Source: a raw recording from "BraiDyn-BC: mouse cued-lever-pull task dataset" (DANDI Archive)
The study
25 water-restricted, head-fixed mice were trained over 15 sessions to pull a lever with the right forelimb within 1 s of a tone and hold it for water, during wide-field cortical calcium imaging. Rest and sensory stimulation under anaesthesia were also recorded.

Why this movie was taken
One of many session recordings, not chosen for its content. Awake female VG1-GC#52 (VGluT1-Cre::Ai162, 113 days), training day 3. GCaMP6s in excitatory neurons reports population calcium through intact skull, not single cells. Olfactory bulbs top, visual cortex bottom, left hemisphere left. Left panel: blue-excited fluorescence, fixed contrast. Right panel: blue minus violet dF/F against each pixel's 25th percentile in this clip, -6.4% (black) to +24.4% (white); some vessel signal may remain. Excerpt 0-59.4 s, 199 frames, about 0.3 s each (9 raw frames averaged), so fast events are blurred. No scale. Tones (0.2 s): missed at 3.9, 9.8, 15.8, 21.8, 27.8, 41.0, 47.0, 52.9 s; successful at 33.7 s, water 34.0 s. Lever pulls 34.0, 56.1 s. Licks 35.5-36.0, 40.2-40.7, 41.7-42.1, 44.0-44.5, 46.7-47.5, 49.7, 53.5-53.6, 56.2-56.5 s. Body movement was sensed but is not shown.

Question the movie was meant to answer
How does activity across dorsal cortex vary over time, and does it relate to tones, pulling, water, licking or body movement?

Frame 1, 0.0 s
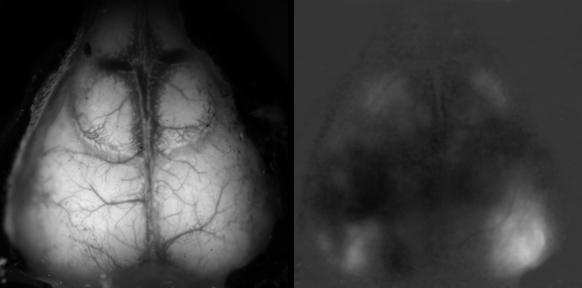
Excitatory neurons across the mouse's dorsal cortex carry GCaMP6s, which brightens when calcium enters active cells, so each point reports the pooled activity of many neurons and their processes through the skull. From front to back, the view takes in the olfactory bulbs, frontal and motor cortex, somatosensory cortex, midline retrosplenial cortex and visual cortex, with the two hemispheres meeting beneath the midline sinus. Long-range corticocortical, callosal and thalamic connections normally coordinate these areas, while arousal and movement change their activity widely. At training day 3 the animal is still learning that a tone predicts water if it pulls the lever, so the recording can test whether activity follows tone, action, reward or spontaneous behaviour.

Before any tone or recorded lick in this clip, the cortex is active in patches. Posterolateral cortex, probably visual and neighbouring higher visual areas, is strongly active in the right hemisphere and more weakly and focally in the left. Anterolateral frontal cortex is mildly raised on both sides, whereas central sensorimotor and parietal cortex lies below its 25th-percentile reference, thus relatively quiet. The posterior activity could reflect spontaneous activity, visual input or unshown movement; one frame cannot separate these, and residual blood signal may contribute.

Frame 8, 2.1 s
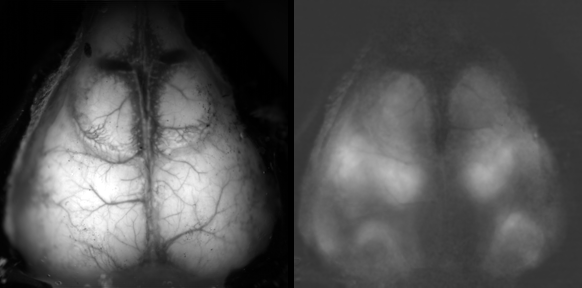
The cortex moves from scattered regional activity to a strong, nearly symmetric sensorimotor activation, with no tone, pull or recorded lick to trigger it. The right visual activity fades within about 0.6 s as excitatory populations in medial frontal cortex, probably secondary motor, rise together in both hemispheres and then ease. Visual cortex, below reference at 0.9 s, rebounds on both sides at 1.5 s. Left lateral somatosensory cortex, likely barrel field, is already active then (about 10%), while the trunk area is only leaving its low. Probable limb and trunk somatosensory cortex lights up on both sides between 1.8 and 2.1 s, reaching about 14%. Whisker or face input from the right side may therefore have come first, with body-related activity following.

The trunk symmetry fits callosal coupling or shared thalamic and arousal drive. A spontaneous body movement, which in other mouse studies activates much of dorsal cortex, is a likely source of the late surge, but the load sensor's average over 0-2 s is ordinary (0.9 of the session mean), so it neither shows nor excludes one starting at the end. Brief brightening along the midline sinus at 1.8 s hints at residual vessel signal, but the regional activation outlasts it.

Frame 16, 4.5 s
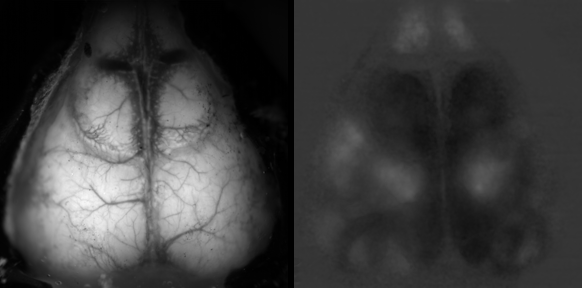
The sensorimotor burst peaks and then collapses, while the olfactory bulbs become active partway through. Probable hindlimb and trunk somatosensory cortex strengthens to about 20% in both hemispheres and stays high from 2.4 to 3.6 s, outlasting the frontal activity, which fades from 3.0 s. The body-load sensor averages 1.4 times its session mean over 2-4 s, which supports sensory feedback from body movement as the source, although slow GCaMP6s decay also prolongs the signal.

Both bulbs begin to brighten at 2.7 s, peak at 3.3-3.6 s and weaken by 4.5 s. Mitral and tufted cells, the bulb's glutamatergic output neurons, are the likely source, perhaps driven by a bout of sniffing or an odour; a blood-flow contribution remains possible.

The missed tone at 3.9 s evokes no clear widespread response. Somatosensory activity falls steeply between 3.6 and 4.2 s, but the frontal decline began before the tone, so the tone need not have caused it. By 4.5 s frontal and midline cortex are below reference, leaving weak trunk foci and a left lateral sensorimotor focus, probably orofacial or forelimb cortex.

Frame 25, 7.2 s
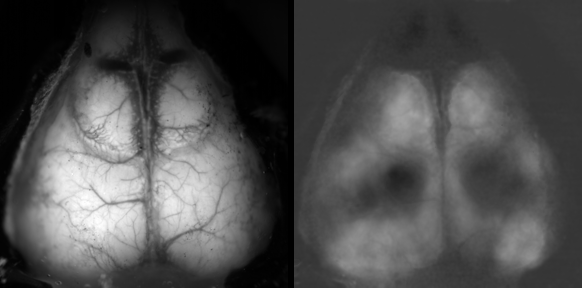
The cortex swaps one state for nearly its opposite: somatosensory areas fall quiet as visual, medial frontal and retrosplenial populations become active. At 4.8 s most of the cortex is low, and the hindlimb/trunk activity is shrinking to a small, mirror-placed focus in each hemisphere, which fits homotopic callosal or shared thalamic drive. Visual cortex switches on in both hemispheres by 5.4 s, medial frontal cortex follows at 6.0 s, and retrosplenial cortex joins by 6.3 s. At 7.2 s the frontal activity is strongest and a lateral band brightens, while central somatosensory cortex lies below reference, most deeply on the left.

No lick, pull or new tone occurs here, and the visual rise comes at least 0.9 s after the missed tone, so an internal state change is likelier than a direct auditory response. Coupled frontal and retrosplenial activity opposing somatosensory cortex resembles the mouse default-mode-like network, perhaps during stillness after movement, but unshown movement or residual blood signal could contribute. The olfactory bulbs drop below reference by about 6 s, ending their earlier bout.

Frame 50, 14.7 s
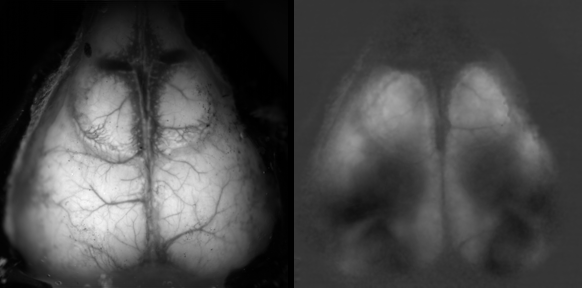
The cortex first fires a very strong bilateral visual burst, then runs through its earlier cycle again, alternating between frontal-retrosplenial and somatosensory-olfactory states. At 7.5 s visual cortex jumps from 9% to about 24% in both hemispheres, its most symmetric strong activation so far, while central somatosensory cortex stays near or below reference. It is back below reference by 8.4 s as activity moves forward: frontal cortex peaks near 16% at 8.7 s together with lateral, probably orofacial and forelimb, sensorimotor areas. By 9.6 s that pattern has collapsed; the probable hindlimb/trunk areas and olfactory bulbs are active together, the bulbs peaking at 10.2 s, with frontal cortex below reference. Retrosplenial and anterolateral frontal populations have returned by 12.3 s, visual cortex fires at 12.6 s, far more strongly on the right, and again on both sides at 13.8 s, then drops while frontal and lateral activity holds to 14.7 s.

The bulbs brighten and frontal cortex falls from 9.0 s, before the missed 9.8 s tone, so that tone did not start the switch, though it could have added to it. Body load is raised over 8-10 s (1.5), which supports movement with the frontal-lateral surge and the switch; bulb and somatosensory activity coinciding a second time favours linked sniffing and movement. The two bulb peaks lie 6.6 s apart, close to the tone spacing, so anticipation cannot yet be excluded. Recruitment of lateral sensorimotor cortex weakens my earlier suggestion of a default-mode state during stillness.

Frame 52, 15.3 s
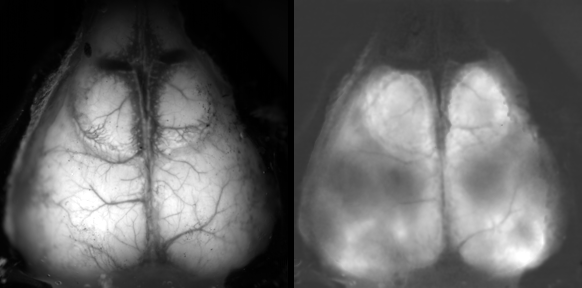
Excitatory populations across almost all of dorsal cortex become active within about 0.6 s, breaking the earlier alternation between regions. Visual cortex leads: quiet at 14.7 s, it switches on in both hemispheres by 15.0 s while central somatosensory cortex deepens below reference, especially on the left. By 15.3 s frontal, retrosplenial and visual areas all surge, and somatosensory cortex rises above reference but remains the least active. The right posterolateral visual region is strongest (about 22%), and a small medial focus on each side probably marks higher visual areas.

The surge precedes the 15.8 s tone and accompanies no pull or lick, so neither that tone nor licking explains it. Body load over 14-16 s is near its session mean (0.9), so a large body movement is unlikely, although a two-second average could hide a brief one. An abrupt shift in arousal is likelier, with visual input or tone anticipation also possible. The olfactory bulbs stay at reference, which argues against a field-wide illumination change and shows they are not tied to every cortical surge. The surge is nearly as large in the blue-excited fluorescence before correction, so it is mainly a calcium signal.

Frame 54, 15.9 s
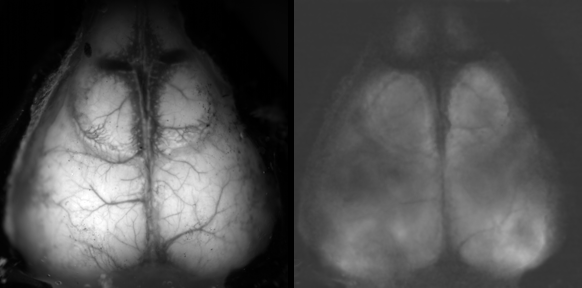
The widespread cortical surge collapses while the olfactory bulbs become weakly active, so the two again move in opposite directions. At 15.6 s frontal activity has eased slightly, more on the left, while right posterolateral visual cortex still holds its peak. By 15.9 s the signal has dropped sharply across frontal, retrosplenial and visual areas, frontal cortex from about 16% to 7%, leaving right visual cortex strongest and central somatosensory cortex low.

The missed tone at 15.8 s falls close to this drop, but frontal activity had already begun easing, and no widespread excitation follows yet. The bulb rise starts at about 15.6 s, just before the tone, so an alerting sniff is unlikely to have begun it.

The collapse is present in the blue-excited fluorescence itself, the violet-excited signal implied by the two panels barely changes, and the image does not shift detectably. Blood flow and brain motion therefore explain little of it; firing probably stopped almost everywhere at once. The left outer margin brightens and dims in step with the adjacent lateral cortex, as scattered light from that cortex would.

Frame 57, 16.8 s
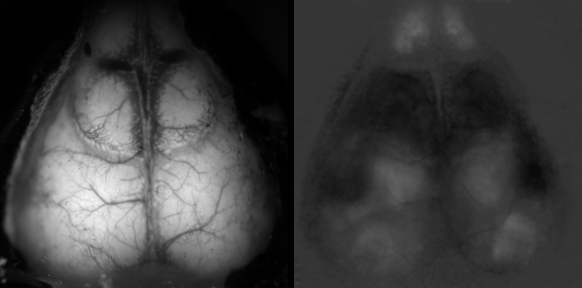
The cortex completes its third switch into the somatosensory-olfactory state, this time out of the near-global surge. Frontal populations fall from well above reference at 15.9 s to well below it by 16.8 s, along with lateral sensorimotor cortex, most deeply on the right. Both olfactory bulbs strengthen modestly, to about 4%. Mirror-placed probable hindlimb/trunk areas emerge by 16.5 s, but mainly because they hold a modest signal of about 6% while their surroundings fall. Visual cortex fades too, lasting longest on the right.

This bout is weaker than the two before it, and body load over 16-18 s is below average (0.8). Sustained movement is therefore not needed for the pairing; sniffing with a slight postural change, or a shared arousal drive, remains possible. The missed 15.8 s tone might have strengthened this switch, but the first such bout preceded its tone, so tones are not required. Frontal signal this far below reference probably combines reduced firing with some uncorrected absorption by blood: the violet-excited signal implied by the two panels falls about a second after the surge, as inflow would produce.

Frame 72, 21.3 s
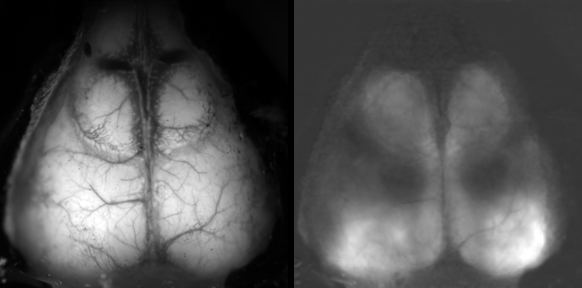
The cortex leaves the somatosensory-olfactory state for frontal-retrosplenial activity, while visual cortex fires in three separate pulses. The trunk foci shrink by 17.4 s, and the olfactory bulbs outlast them slightly, fading by 18.3 s. Anterolateral frontal cortex recovers first, just as visual cortex reaches its low. Visual and retrosplenial activity then returns with frontal cortex at 18.9 s, and visual activity fades through a ring around a weaker centre, perhaps higher visual areas outlasting primary visual cortex. Visual and somatosensory signals plunge by 19.8 s while frontal cortex stays mildly raised. A second bilateral visual-frontal pulse follows at 20.1 s and is gone by 20.7 s, before a third builds to 21.3 s (about 16% left, 23% right), nearly matching the 7.5 s burst and leaving central somatosensory cortex least active.

No lick, pull or tone accompanies these pulses, and body load is low (0.5 over 18-20 s, 0.7 over 20-22 s). They therefore look like spontaneous activity of a quiet animal, spaced about 1.2 s apart, resembling the slow-wave-like bursts reported in awake rest (PMC9722264), although visual input remains possible. The last pulse precedes a tone by about half a second, as before 15.8 s but not 9.8 s, so anticipation is weakly supported.

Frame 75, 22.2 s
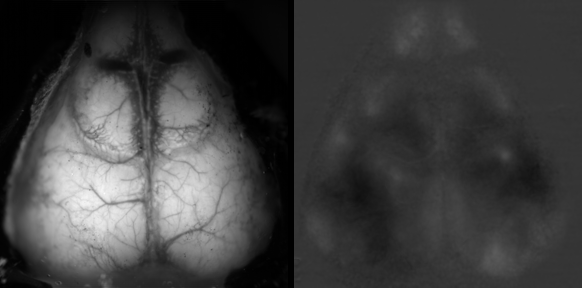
The cortex leaves the visual-frontal state for its fourth olfactory bout, passing activity forward before nearly everything collapses. Visual populations fall sharply by 21.6 s as frontal cortex strengthens on both sides. Frontal activity then drops by 21.9 s, and retrosplenial cortex fades more gradually. By 22.2 s both olfactory bulbs are weakly active, while most of the cortex is below reference, deepest in probable barrel and neighbouring parietal areas.

The missed 21.8 s tone falls within this switch, but the visual decline began before it. Bulb activity has now risen near four successive tones, yet its timing drifts: it began more than a second before the 3.9 s tone, about 0.7 s before the 9.8 s tone, and close to the 15.8 s and 21.8 s tones. That drift fits an internal rhythm of about 6.6 s better than a response to each tone, though alerting or anticipatory sniffing could still add to it. Somatosensory pairing is weaker this time: only small, unequal foci stand out, probably limb or whisker areas. The visual fall is present in the blue-excited fluorescence, with only a small accompanying change in the implied violet signal, so it mainly reflects reduced firing.

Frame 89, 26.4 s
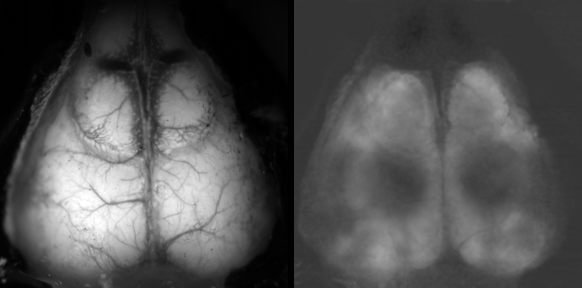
The cortex completes its olfactory-somatosensory bout, fires a brief frontal burst, then rebuilds the broad frontal-retrosplenial-visual state. By 22.8 s weak bands light up in probable limb/trunk somatosensory cortex, stronger on the left, so my last note called that pairing weak too early: it was delayed. The anterior midline sinus brightens with them, as at 1.8 s, probably from blood in the sinus. The bulbs peak at 23.4 s and stay active through 23.7 s while visual cortex sinks far below reference. That low is present in the blue-excited fluorescence with little violet change, so it is probably mostly reduced firing.

At 24.3 s anterolateral frontal populations surge to about 17% in both hemispheres as the bulbs fade, then mostly collapse by 24.9 s. In other mouse work this region drives licking and face movements (PMC10255067), but no lick is recorded and body load over 24-26 s is low (0.4); a small orofacial movement or an internal event is possible. Frontal cortex recovers by 25.8 s, and visual and retrosplenial cortex join at 26.1 s. That is about 1.7 s before the next tone, so a fixed visual lead of half a second looks less likely.

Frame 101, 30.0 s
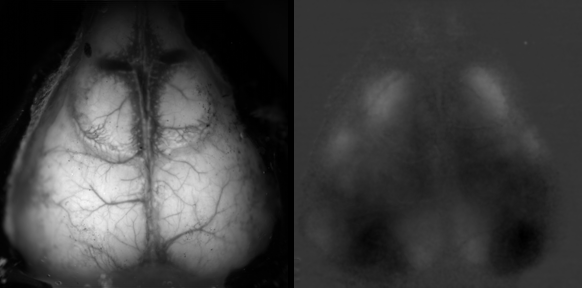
The cortex repeats its near-global surge, then breaks into separate regional bursts. By 27.0 s frontal, retrosplenial and visual populations rise together, the right posterolateral visual cortex strongest as at 15.3 s, with central somatosensory cortex least active. Visual activity halves by 27.3 s just as anterolateral frontal cortex peaks at about 24%, the strongest frontal burst so far; both decline by 28.2 s. The missed 27.8 s tone falls within this decline, which had already begun.

A focus in left lateral somatosensory cortex, probably barrel field, is present from 26.7 s and persists beyond 28.8 s. With a much weaker right counterpart, it suggests input from right-sided whiskers or face rather than a shared arousal signal.

Medial frontal cortex outlasts anterolateral cortex at 28.8 s. At 29.1 s visual and retrosplenial cortex fire on both sides while anterolateral frontal cortex is still below reference; by 29.4 s that frontal area surges to 19% and visual activity has halved. Activity has again passed from posterior to frontal cortex within one frame, with body load low throughout (0.4-0.5), so body movement is unlikely to drive it. At 30.0 s only anterolateral frontal and weaker lateral sensorimotor activity remain, perhaps orofacial movement without licking. The olfactory bulbs show no clear rise near this tone, weakening a tone link.

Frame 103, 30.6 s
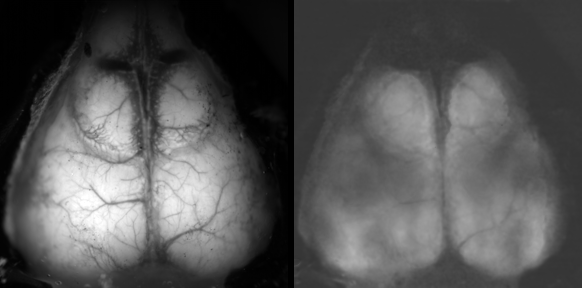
Excitatory populations across dorsal cortex surge again, in the order seen near 15 s: visual cortex first, then almost everything. By 30.3 s visual and posterior retrosplenial areas switch on in both hemispheres, the visual areas from below reference 0.3 s earlier, while anterolateral frontal activity fades and central somatosensory cortex sinks. A weak medial frontal strip along the midline also rises. By 30.6 s frontal and retrosplenial cortex are strongly active, and somatosensory areas are above reference but among the least active.

The repeated order suggests a recurring brain-wide event, perhaps an arousal shift starting with visual or thalamic drive; visual input could also trigger it. Body load over 30-32 s is low (0.6), so sustained body movement is an unlikely cause, although small face or eye movements are not measured. No lick or pull accompanies it, and it falls 2.5 s after one tone and 3.1 s before the next, weakening tone anticipation as the general cause.

The olfactory bulbs stay low, so uniform brightening cannot explain the pattern.

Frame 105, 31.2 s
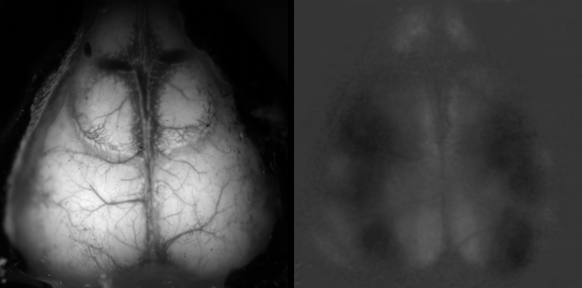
The near-global surge collapses from visual cortex outward as the olfactory bulbs become weakly active, repeating the exchange seen near 15.9 s. By 30.9 s a mirror-placed patch in each hemisphere, probably within primary visual cortex, has already dropped while neighbouring visual, retrosplenial and frontal populations remain raised. By 31.2 s those patches and lateral sensorimotor cortex are below reference, and weak activity persists along medial frontal and, more clearly, retrosplenial cortex. Both bulbs, faint at 30.9 s, are now distinct but reach only about 2%.

This bulb rise comes 3.4 s after one tone and 2.5 s before the next, so a tone is not needed; sniffing linked to a spontaneous arousal shift is more likely. The 27 s surge ended without a clear bulb rise, however, so the coupling is not obligatory. No hindlimb/trunk focus stands out yet.

The symmetric visual drop suggests a shared thalamic or callosal influence. The blue-excited fluorescence falls with it while the violet-excited signal implied by the two panels stays level, so reduced firing, rather than blood absorption, is the main reading.

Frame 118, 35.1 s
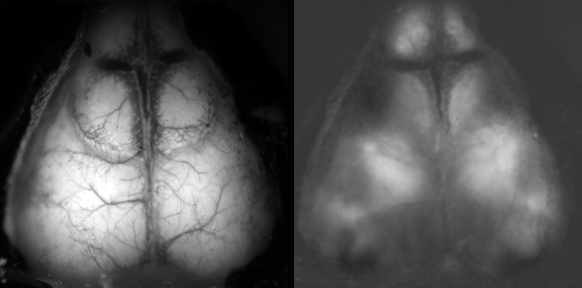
The cortex makes its first rewarded pull of this clip by entering the same somatosensory-olfactory state it reached spontaneously, and starts to do so before the tone. Signal first drops almost everywhere at 31.8 s. The weak bulb bout fades by 32.4 s without hindlimb/trunk activation, so the two can uncouple. Visual cortex then rebounds, more strongly on the left, with medial frontal cortex rising from 32.7 s.

At 33.3 s medial frontal cortex jumps to about 14% and lateral, limb and trunk sensorimotor areas rise to 5-7%, before the 33.7 s tone. By 33.9 s, around the tone and the 34.0 s pull, frontal activity has fallen and the probable limb/trunk areas stand out in both hemispheres, more strongly on the left. The tone therefore did not start this activation. In other mice limb somatosensory cortex predicts self-initiated lever pulls best (PMC9671502), so this pull may already have been in preparation, or the mouse had begun to move. The bilateral pattern suggests whole-body movement or posture.

After water at 34.0 s, the bulbs strengthen, and by 35.1 s somatosensory (about 16%), probable barrel and medial frontal populations are strongly active. This precedes the 35.5 s licks, so recorded licking did not start it. Body load over 34-36 s rises to 1.9 times its mean, so body movement is the likeliest driver; sniffing, whisking or reward arousal may contribute.

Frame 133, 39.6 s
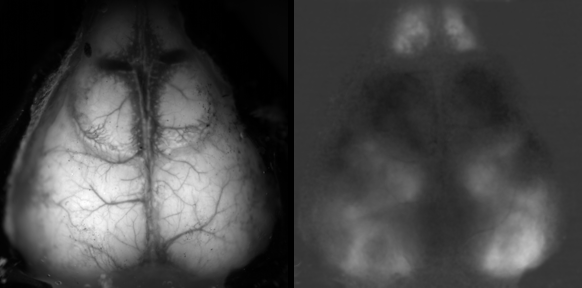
The rewarded mouse drives its strongest somatosensory activation of the clip, then holds the olfactory bulbs active as cortex winds down. Probable limb/trunk populations reach a plateau of about 24% on both sides from 36.0 s, as the lick bout ends, to 36.9 s. Anterolateral frontal cortex, low on the left at 35.1 s, has risen too, which fits its known tongue-motor role, although lateral and visual areas rise with it. Strong somatosensory signal persists at 37.2 s without licks. Body load is at its highest here, 1.9 and 2.0 times the session mean over 34-36 and 36-38 s, so continuing body movement is the likely cause, with slow GCaMP6s decay prolonging it.

By 39.0 s anterolateral frontal cortex is below reference. The trunk foci shrink by 39.6 s, as body load returns to 0.8, while visual cortex strengthens, more on the right, around a weaker centre as near 19 s. Both bulbs remain active through this quieter spell, their longest bout, so sniffing or arousal, perhaps in search of more water, outlasts the strongest movement. Visual activity now rises alongside active bulbs with frontal cortex low, so the earlier bulb-visual opposition is not fixed.

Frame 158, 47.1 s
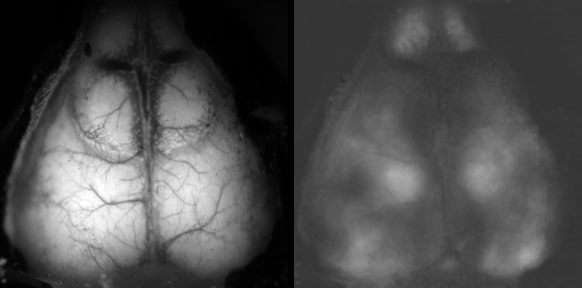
The mouse stays in its somatosensory-olfactory state for the whole interval, and bouts of licking modulate it. No new water arrives, so the animal is probably checking the spout for more. Frontal cortex, below reference at 39.6 s, rises with lateral sensorimotor cortex as licking starts at 40.2 s, and again with licks at 44.0 and 46.7 s, reaching 3-6% during or just after each bout. Its anterior part falls back at 43.2 and 45.9 s. This repeated pairing fits tongue and jaw drive with orofacial feedback better than the single bout near 36 s could show.

Probable hindlimb/trunk populations also wax and wane, peaking at about 20% near 41.4-42.6 s and again at 45.0 s, after licking begins, and shrinking to about 6% by 46.5 s without switching off. Body load is above average for most of this time (1.2-1.5 over 40-46 s), so movement accompanying the licking is likely. The bulbs stay active in every frame, consistent with sustained sniffing or arousal, while visual activity weakens from its right-sided peak.

The frontal rise precedes the 41.0 s tone, and licking precedes the 47.0 s tone, so neither is needed.

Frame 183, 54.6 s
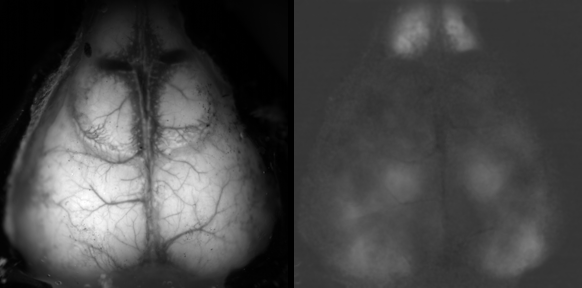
The mouse remains in its somatosensory-olfactory state, but the body-related activity surges twice and then winds down. Probable hindlimb/trunk populations peak at about 20% on both sides at 48.3 s, about 0.8 s after licking stopped, with limb and visual areas also raised, and again at about 15% at 50.1 s, just after the single lick at 49.7 s. Trunk activity thus trails licking, as it did near 45 s. Body load is raised over 48-52 s (1.3-1.4), so posture or body movement accompanying spout checks probably drives it, although a delayed response to the missed 47.0 s tone is possible for the first surge.

Right visual cortex peaks with the second surge, near 20%, and stays strong at 51.0 s, when frontal cortex is slightly below reference. Most regions are weak at 52.2 s, and body load falls to 0.7 over 52-54 s. Probable barrel foci appear on both sides at 52.8 s; frontal, lateral and trunk populations rise from 53.4 s with brief licking and fade by 54.6 s. This again fits orofacial activity around licking, but the missed 52.9 s tone is too close to separate.

The bulbs dip to about 4% at 52.8-53.4 s and recover without switching off, suggesting that sniffing or arousal varies while the post-reward state persists, unlike the earlier rapid cycling.

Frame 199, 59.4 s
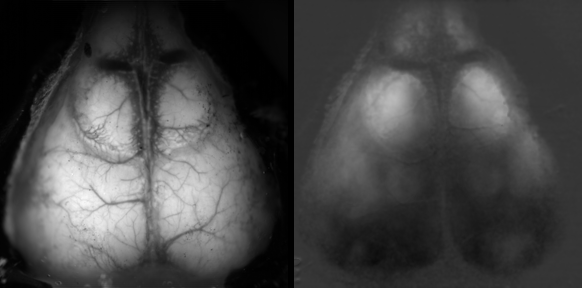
The cortex responds to an unrewarded pull with a bilateral sensorimotor surge, then quietens before a frontal burst in the last frame. Trunk foci fade by 55.5 s, leaving a probable right barrel-field focus, and trunk activity is still only about 3% at the 56.1 s pull. By 57.0 s, after the pull and brief licking, probable limb/trunk populations reach 10-12% in both hemispheres, about half the level after the rewarded pull. No tone or water accompanies this pull, so reward is not needed; sensory feedback from pulling and posture is likely, with body load slightly raised (1.1). The near symmetry again favours whole-body movement over the right forelimb alone. Unlike the first pull, no clear trunk rise precedes this one.

The surge shrinks to trunk foci by 57.9 s as the olfactory bulbs, almost silent at 56.7 s, recover to about 8%; they ease to about 4% by 58.5 s and hold there. Visual cortex sinks below reference, mainly on the left. At 59.4 s anterolateral frontal cortex jumps to about 13% in both hemispheres. No lick is recorded and body load is low (0.4), as at 24.3 and 30.0 s, so licking cannot explain every frontal burst; orofacial movement or arousal may drive it. With only one frame, whether the long post-reward state has ended cannot be told.

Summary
Excitatory populations linked by callosal, corticocortical and thalamic connections shift together between regional states, probably paced by arousal and movement. From 0 to about 33 s the cortex cycled, mostly without any recorded trigger. Frontal, retrosplenial and visual activity (for example 7.5, 21.3 s) alternated with olfactory-bulb and probable hindlimb/trunk somatosensory activity (3.3, 10.2, 16.8, 23.1 s), the bulbs peaking about every 6.6 s. Near-global surges broke in at 15.3, 27.0 and 30.6 s, the last two while body load was well below average.

Limb/trunk areas and medial frontal cortex began to rise at 33.3 s, before the 33.7 s tone. They were strong with the bulbs at 35.1 s and peaked at about 24% from 36.0 s, when the body-load sensor was at its highest (1.9-2.0 times its mean). A somatosensory-olfactory state then waxed and waned until about 54.6 s. Frontal activity often rose around licking. An unrewarded pull at 56.1 s preceded a smaller bilateral somatosensory surge (57.0 s), and in the last frame (59.4 s) anterolateral frontal cortex was strongly active.

The main bursts and falls appear in the blue-excited fluorescence before correction, and the image hardly shifts, so they are mostly calcium signals; residual blood absorption may deepen some lows, as after the 15.3 s surge.

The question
The movie answers it partly. Activity changes within a second, mostly in both hemispheres, and often without a recorded event (0.0, 15.3 s). Missed tones evoke no consistent excitation. Before 33 s they fell while frontal activity was declining, but each decline began before its tone, and bulb bouts drifted from before the 3.9 s tone to just after the 21.8 s tone. Body movement is the clearest correlate: averaged over 2 s, load rose with trunk somatosensory and bulb activity (rank correlations about 0.7 and 0.6), but not with frontal or retrosplenial activity. The load sensor does not separate limb, trunk and face movements. Both pulls coincide with or precede strong somatosensory activity (35.1, 57.0 s), but the first rise began before its tone and only one pull was rewarded, so preparation, movement and water cannot be separated. Licking is linked to modest frontal and lateral rises (40.8, 44.7 s), yet larger frontal bursts occur without licks and at low load (24.3, 59.4 s).

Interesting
1. Olfactory-bulb bouts accompany trunk somatosensory activity (10.2, 23.1, 35.1 s) but can occur alone (31.2 s) and outlast movement (39.0 s). The same pairing appears in this mouse's no-tone rest recording, where the main body movement brings trunk and bulb activity together, and in another mouse. I am fairly sure of the pairing, less of its cause. Recording breathing, pupil and body video, with nasal airflow blocked in some sessions, would test whether sniffing drives the bulbs.

2. Visual cortex led frontal cortex by about 0.3 s in several events (15.0, 29.1, 30.3 s), but frontal cortex rose first before the 27.0 s surge. Most of these came at low body load, so they may be spontaneous events of a quiet animal rather than movement signals. My confidence in a fixed order is low, as this mouse's rest recording shows no clear lead. Faster frames, darkness and eye and face video would test it.

3. Rapid cycling gave way to a state lasting about 20 s after water. Raised body load through most of it suggests prolonged movement and spout-seeking rather than reward alone, though the bulbs stayed active when load dipped. This happened once, so my confidence is low. Comparing many rewarded, omitted-reward and free-water trials, matched for movement, would separate reward from action; imaging noradrenaline or acetylcholine sensors could identify the modulator.

